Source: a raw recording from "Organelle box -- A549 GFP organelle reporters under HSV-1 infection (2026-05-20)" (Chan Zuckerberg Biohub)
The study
Live A549 human lung adenocarcinoma cells, each well carrying one of eight GFP-tagged organelle markers, are left uninfected or infected with mCherry-tagged herpes simplex virus 1 (HSV-1) at MOI 3 and filmed on a spinning-disk confocal.

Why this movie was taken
It is one of 16 infected fields (well B2) for the GOLGA2 marker; 9 uninfected fields (well A2) are the control. The collection pairs organelle, label-free, virus and DNA signals in the same cells. Four panels show one field. Top left: GFP-GOLGA2 (Golgi apparatus), a maximum projection that may not span the whole cell depth. Top right: phase reconstructed from brightfield, one plane. Bottom left: viral mCherry, which fills infected cells, one plane. Bottom right: Hoechst (DNA), one plane. There are 8 frames, at 0, 3, 6, 9, 12, 15, 18 and 21 h after virus was added; 0.349 µm per pixel. Fluorescence has fixed contrast and gamma 0.7, and the brightest parts can saturate. Bleaching, drift and focus are not corrected. Cells can move, divide or detach unseen between frames. Fields of one well may overlap and are not independent replicates. The field was not chosen for what it shows.

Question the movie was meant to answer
Do the Golgi marker, cell shape, viral mCherry and DNA signal change over 21 h after virus addition, and if so when and in which cells, compared with uninfected fields?

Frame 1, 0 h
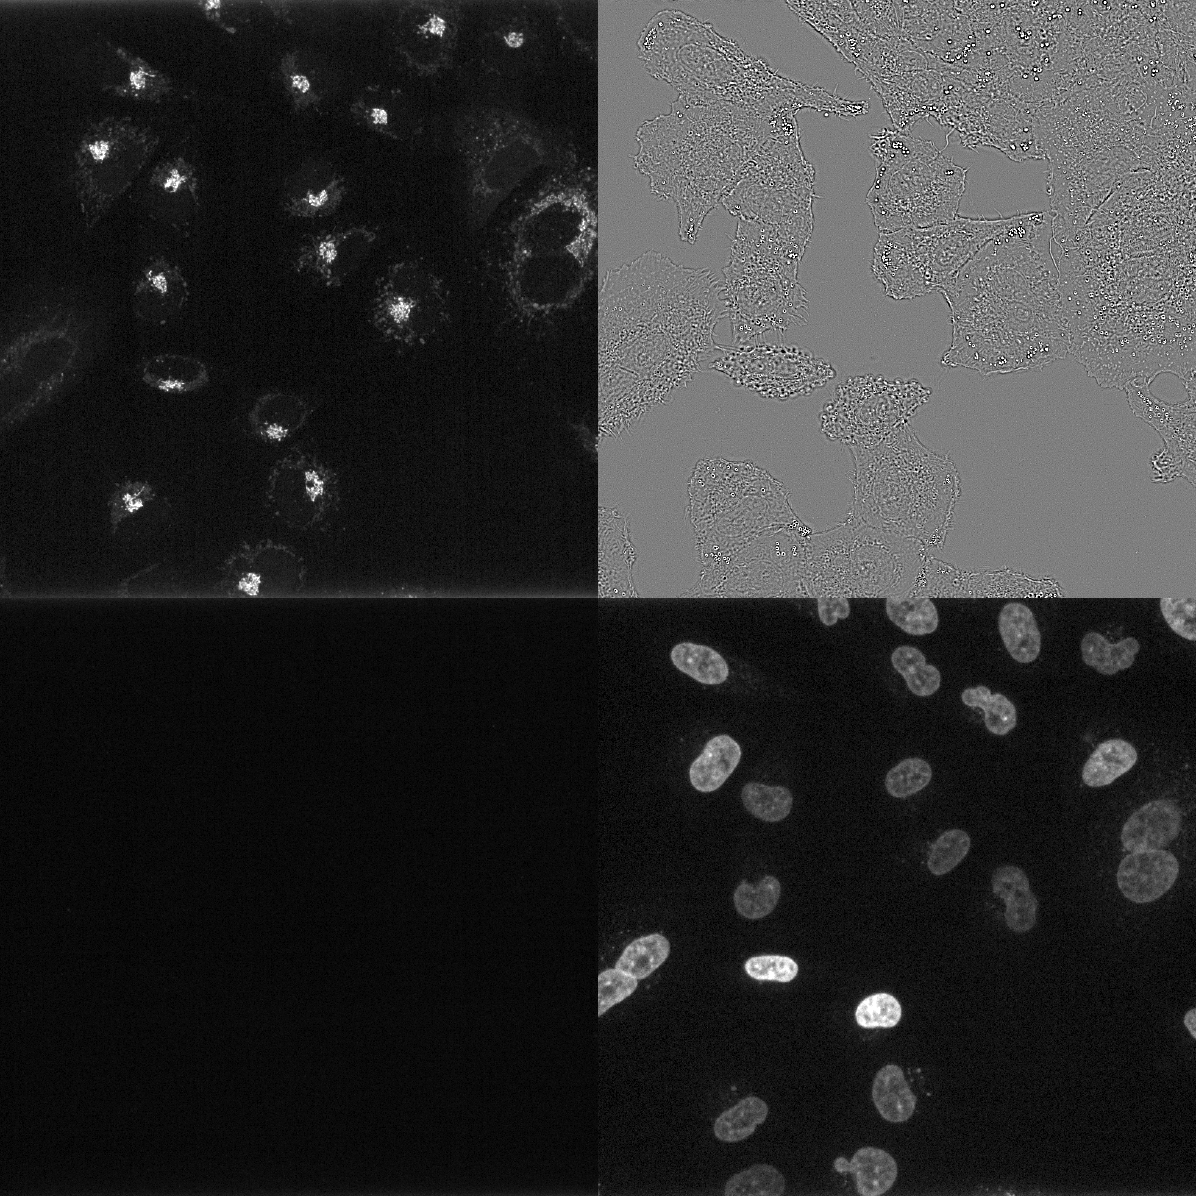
These A549 cells are running a normal secretory pathway just as HSV-1 arrives. GOLGA2 (GM130) is a cis-Golgi matrix protein that helps tether incoming vesicles and link stacks into a ribbon, which dynein normally gathers along microtubules near the centrosome. Most cells here show that arrangement: GFP-GOLGA2 forms one compact, knotted cluster beside the nucleus, with faint puncta around it that may be peripheral Golgi elements or ER-exit-site pools. A few large cells already differ. Two with paired nuclei, perhaps binucleate, and one with a single large nucleus in the upper island carry the marker as a diffuse or granular perinuclear haze. Uninfected wells contain such cells too, so scattered Golgi signal alone will not prove infection.

HSV-1 replicates its DNA in the nucleus and uses Golgi-derived and endosomal membranes to envelope its capsids; in other cells, infection fragments the Golgi late (PMC7948757). The experiment asks whether that happens here, and whether it follows viral gene expression cell by cell.

No cell yet makes detectable viral mCherry, as expected before expression begins. The cells are flat and spread in loose islands, and the Hoechst-stained nuclei are intact, several of them lobed. Two smaller, granular cells have compact, bright nuclei, possibly because they are less spread or recently divided, or because they are stressed, but not through viral expression.

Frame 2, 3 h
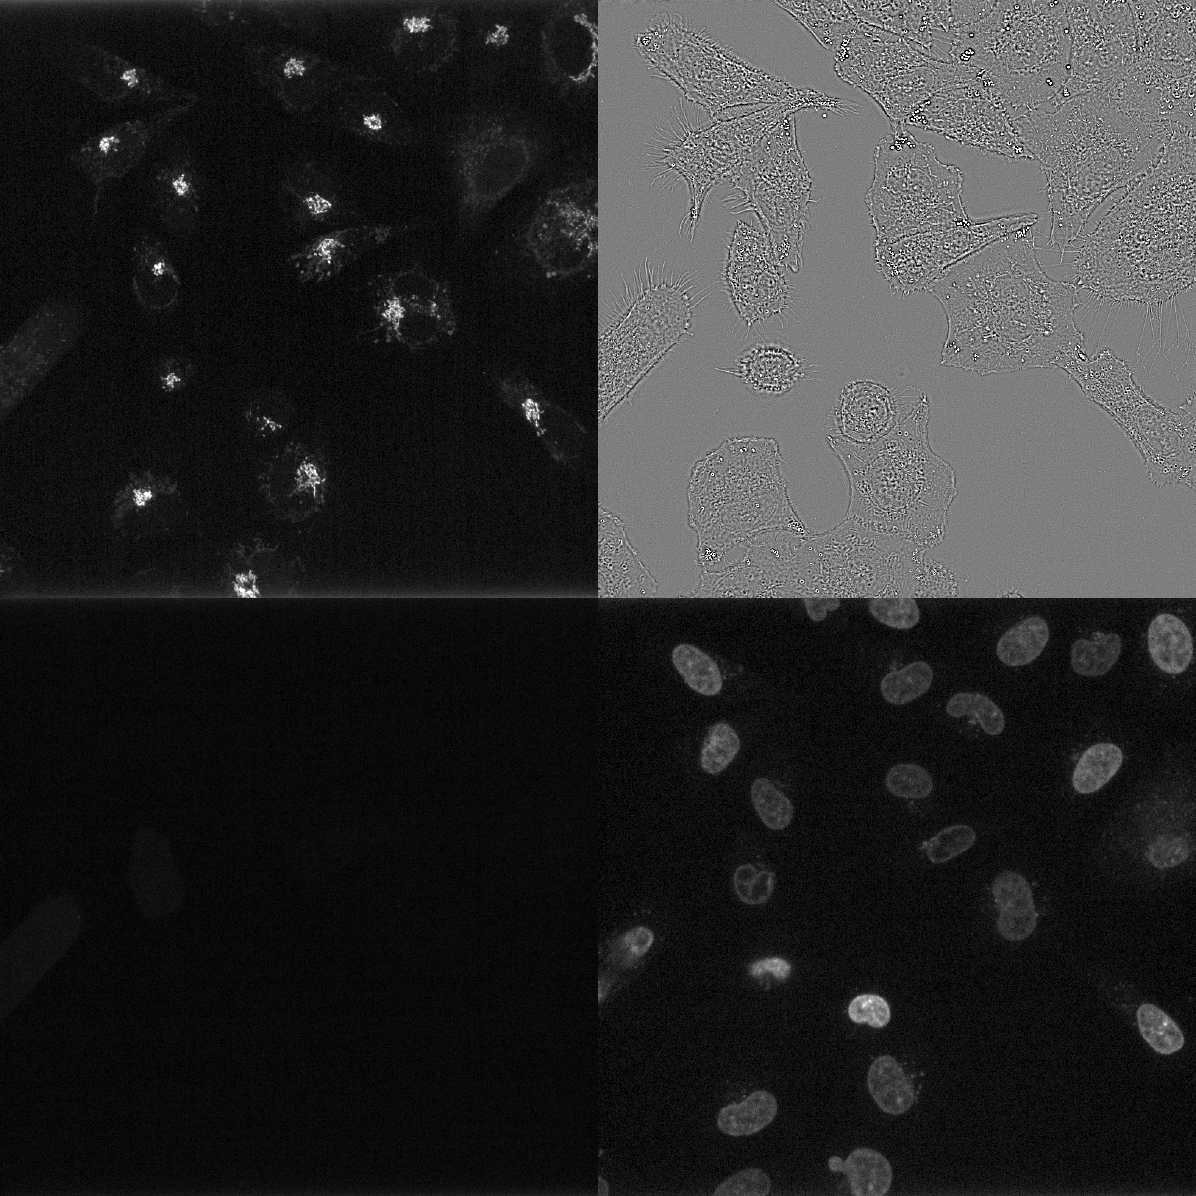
HSV-1 gene expression has become detectable in a few cells, and their nuclei are already being reorganised. Faint mCherry now fills the large cell at the left edge and the spindle-shaped cell above the two granular ones, with a barely visible trace in a cell of the central island. In these last two, Hoechst has retreated from the nuclear interior to a rim, in one case with thin partitions between dark compartments. Viral replication compartments probably account for this, as they are known to displace host chromatin (PMC5378911).

The Golgi does not yet follow suit. The spindle-shaped cell keeps a compact GOLGA2 cluster; the central one's is somewhat stretched, perhaps with cell shape, and the left-edge cell's marker was already diffuse at 0 h.

Several cells have pulled in their edges, leaving retraction fibres, and the two granular cells have rounded. Many of these lack detectable mCherry. Uninfected fields are expanding over the same interval, so ordinary motility is a poor explanation; infection below detection, or a response to the inoculum itself, is more likely.

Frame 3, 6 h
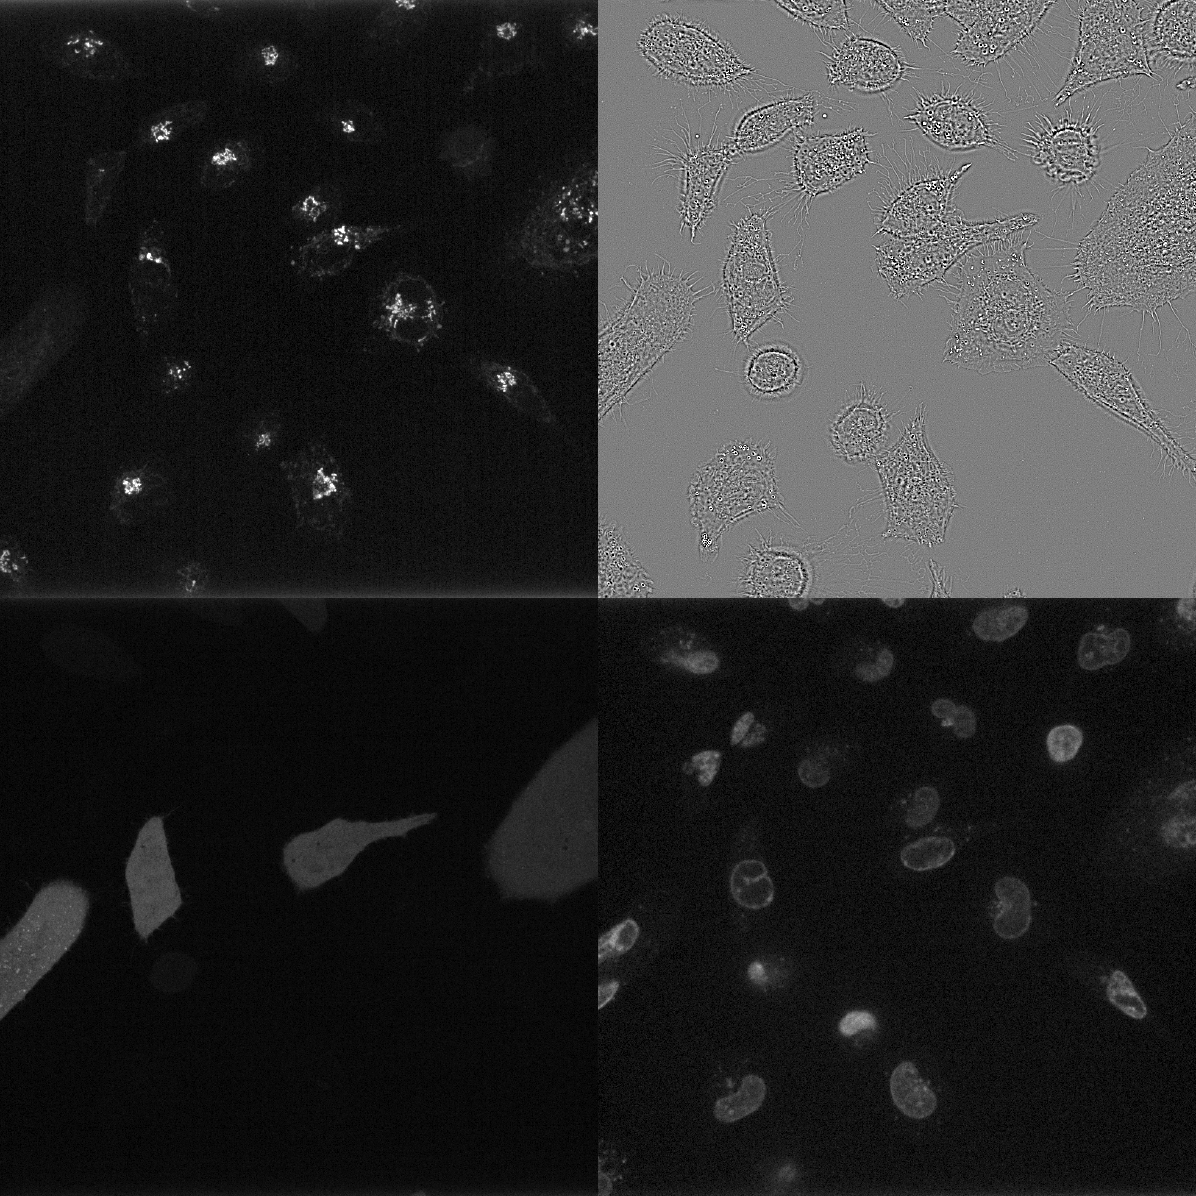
Viral gene expression is accelerating in the first infected cells and becoming detectable in others, so infection is running asynchronously. mCherry is now strong in the left-edge, spindle-shaped and central-island cells, moderate in the large right-edge cell, and faint in one rounded granular cell and a few near the top.

The Golgi begins to come apart, but not strictly after the reporter appears. The spindle-shaped cell's GOLGA2 cluster has shrunk to a few spots over a weak perinuclear haze, and the faintly expressing upper-left cell's has split into spots. The large central cell's cluster has also loosened across its nuclear cleft with no mCherry yet. The central-island cell keeps a smaller cluster among fine puncta.

Hoechst remains confined to rims and partitions in the spindle-shaped and central-island cells. The elongated cell at the right has gained dark nuclear compartments without visible mCherry, so replication compartments may precede detectable reporter, although nuclear folding could look similar.

Most cells have contracted onto retraction fibres and the upper island has broken apart, regardless of mCherry; cells cover about 53% of the field, down from 68% at 0 h. Uninfected fields expand over these hours, so the contraction belongs to the infected well, probably early infection or a response to the inoculum.

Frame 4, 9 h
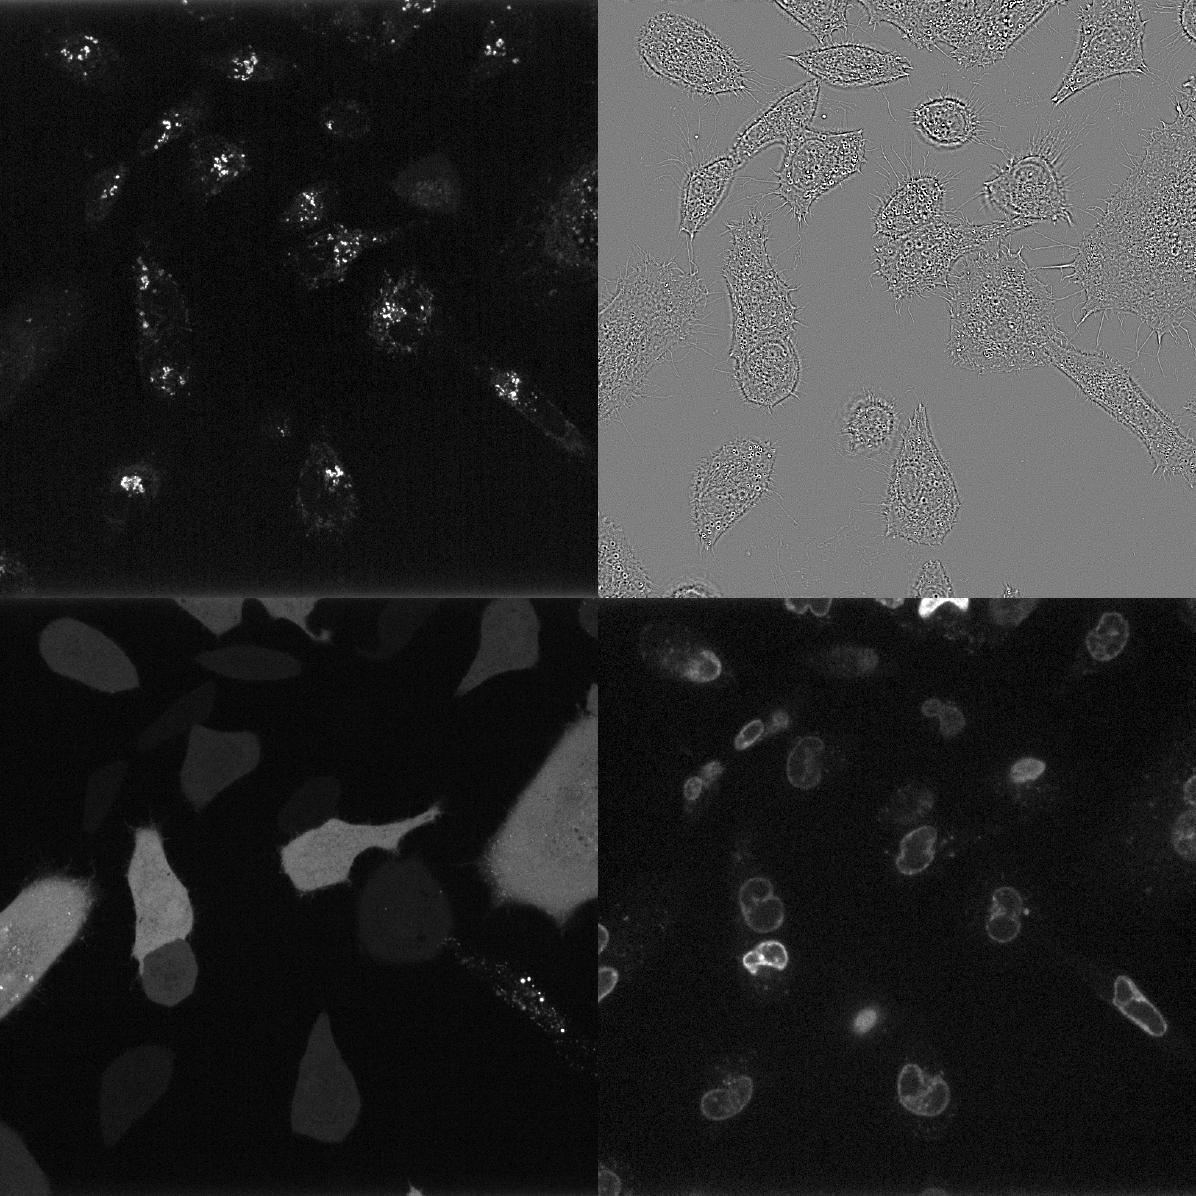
Infection has become nearly field-wide: most cells that lacked mCherry at 6 h now express it, while the first cells have brightened further. Chromatin follows the same sequence in the newcomers. The two lower cells, the large central cell and the once-rounded granular cell now confine Hoechst to rims and partitions, so several indented nuclei seen earlier were probably early infections.

The Golgi is loosening in step with expression. GOLGA2 is strewn as fragments along the spindle-shaped cell, broken up in the central-island cell, and reduced to scattered puncta in the right-edge cell; the faintly expressing lower-left cell keeps a compact cluster. Disrupted ribbon tethering or microtubule changes could underlie this. Of the rounded mCherry-negative cells, the upper one has a shrunken cluster and the lower granular one only a few faint spots, while the third, in the upper right, has had diffuse GOLGA2 since 0 h and has lost nothing.

The elongated right cell's nuclear compartments have enlarged, and its mCherry appears mainly as puncta. The brightest lie inside the nucleus, against the Hoechst rim, so tagged viral protein is probably collecting at nuclear assembly or aggregation sites; dimmer ones lie in the cytoplasm.

Some cells, including the granular one, have respread, so contraction was partly reversible.

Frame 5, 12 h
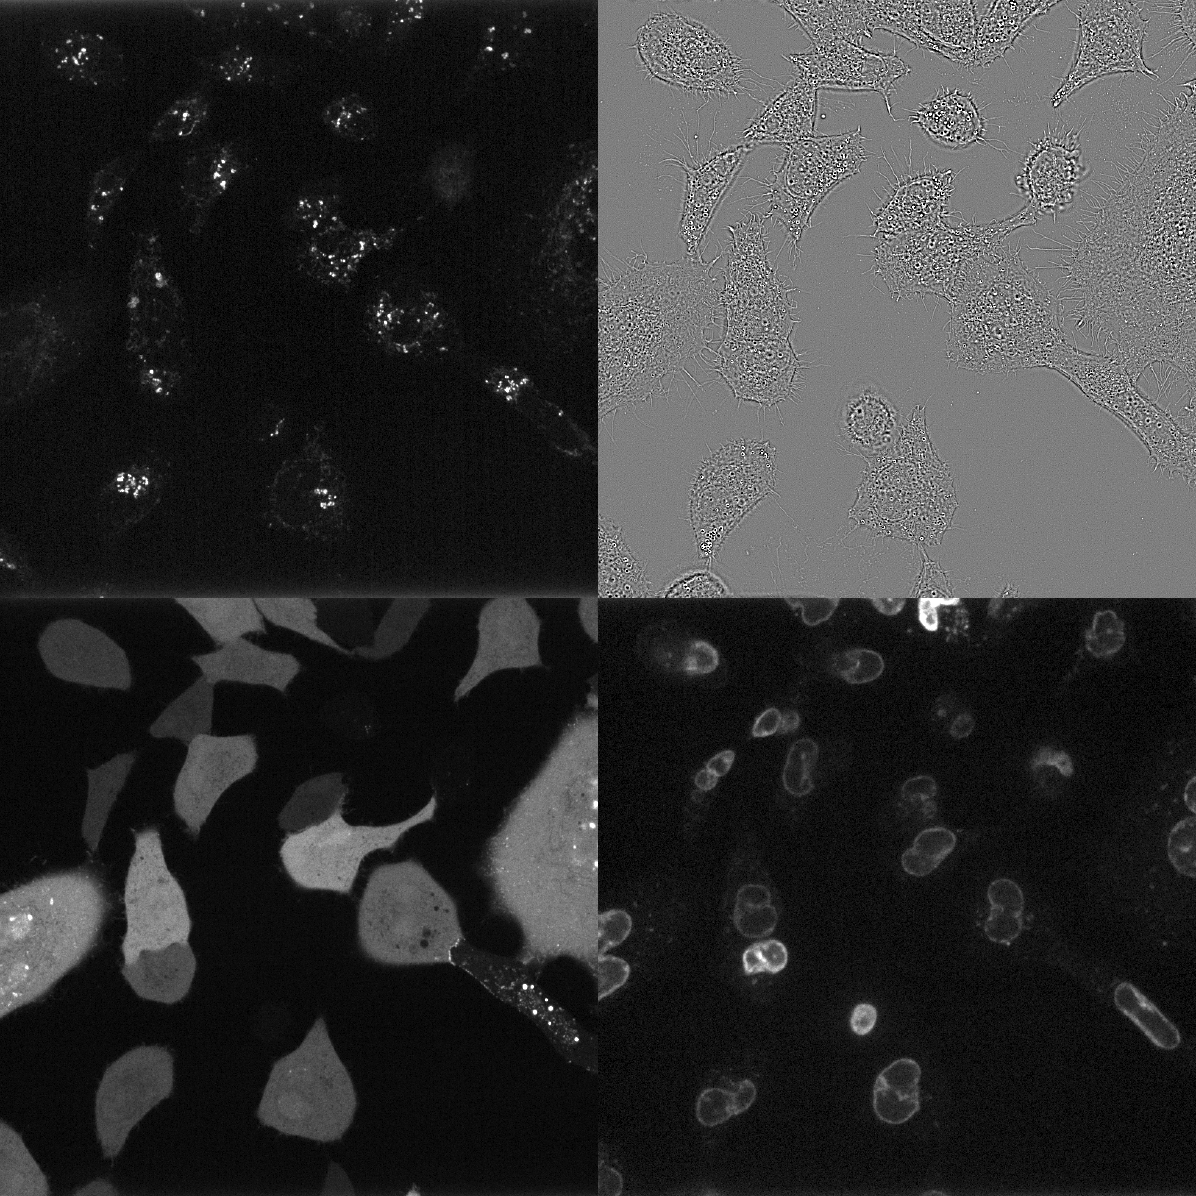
Infection is moving from onset into the high-expression phase. The later cells are catching up: the large central, two lower and upper cells fill with mCherry, while the spindle-shaped and central-island cells brighten less. Chromatin marginalisation follows: an upper cell gains a Hoechst rim, and the elongated right cell's two dark compartments now look like one, consistent with replication compartments coalescing.

Golgi dispersal is spreading too. GOLGA2 forms separate fragments around the large central nucleus and in several upper cells, while the lower-left cluster has only loosened into spots. In the upper rounded cell the cluster has broken into spots although its mCherry is barely detectable. Stacks probably lose their ribbon links before dispersing fully.

The elongated cell's mCherry sits in two pools: bright foci within the Hoechst rim, and a line along its surface and its contact with the large central cell, which suggests membrane association. In the right-edge and left-edge cells mCherry also collects in nuclear foci, so this pool is not peculiar to one cell. The large central cell has formed mCherry-excluding vacuoles.

Many cells respread, but the rounded upper-right cell with almost no mCherry is blebbing, with an irregular nucleus, and may be dying. Its GOLGA2 was diffuse from the start, so it says nothing about viral dispersal.

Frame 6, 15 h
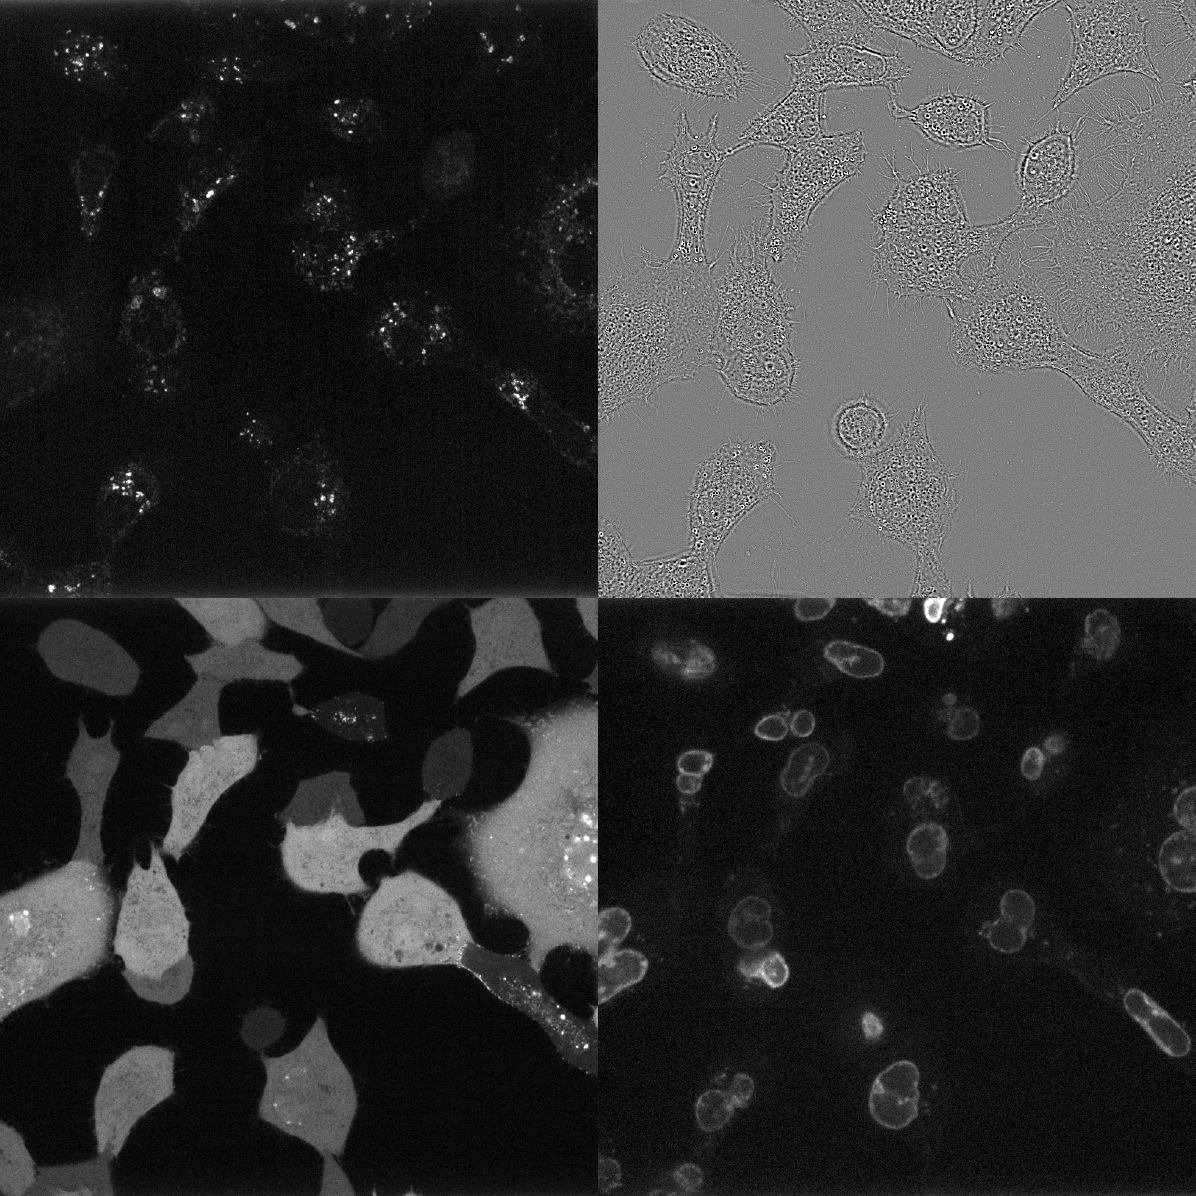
Infection is now clear even in the last weakly expressing cells, while the early cells level off. The large central cell has caught up with the central-island and spindle-shaped cells, which barely brighten, so reporter output may be nearing a plateau. The blebbing cell I thought might be dying has instead respread into a smooth oval, switched on clear mCherry and gained Hoechst-rimmed nuclear lobes; its GOLGA2 remains diffuse. The small rounded cell above the lower pair also expresses clear mCherry, but its nucleus is smaller and irregular, perhaps from stress.

The upper rounded cell has spread too, with weak diffuse mCherry and a clump of bright puncta beside its nucleus, among GOLGA2 that is now a few separate spots. Viral protein on Golgi or endosomal membranes could explain that clump, though differing optical sections cannot establish overlap. The foci in the right-edge and elongated cells are different: the brightest lie inside the Hoechst rim, at the edge of the cleared interior, apart from GOLGA2. They are probably nuclear assembly or aggregation sites; in other work, some fluorescent tags on the capsid protein VP26 aggregate in the nucleus (PMC3432071), but the tagged protein here is not known.

GOLGA2 is finer and dimmer in the spindle-shaped and central-island cells, while the lower-left cluster only loosens, so dispersal remains graded and does not simply track mCherry level.

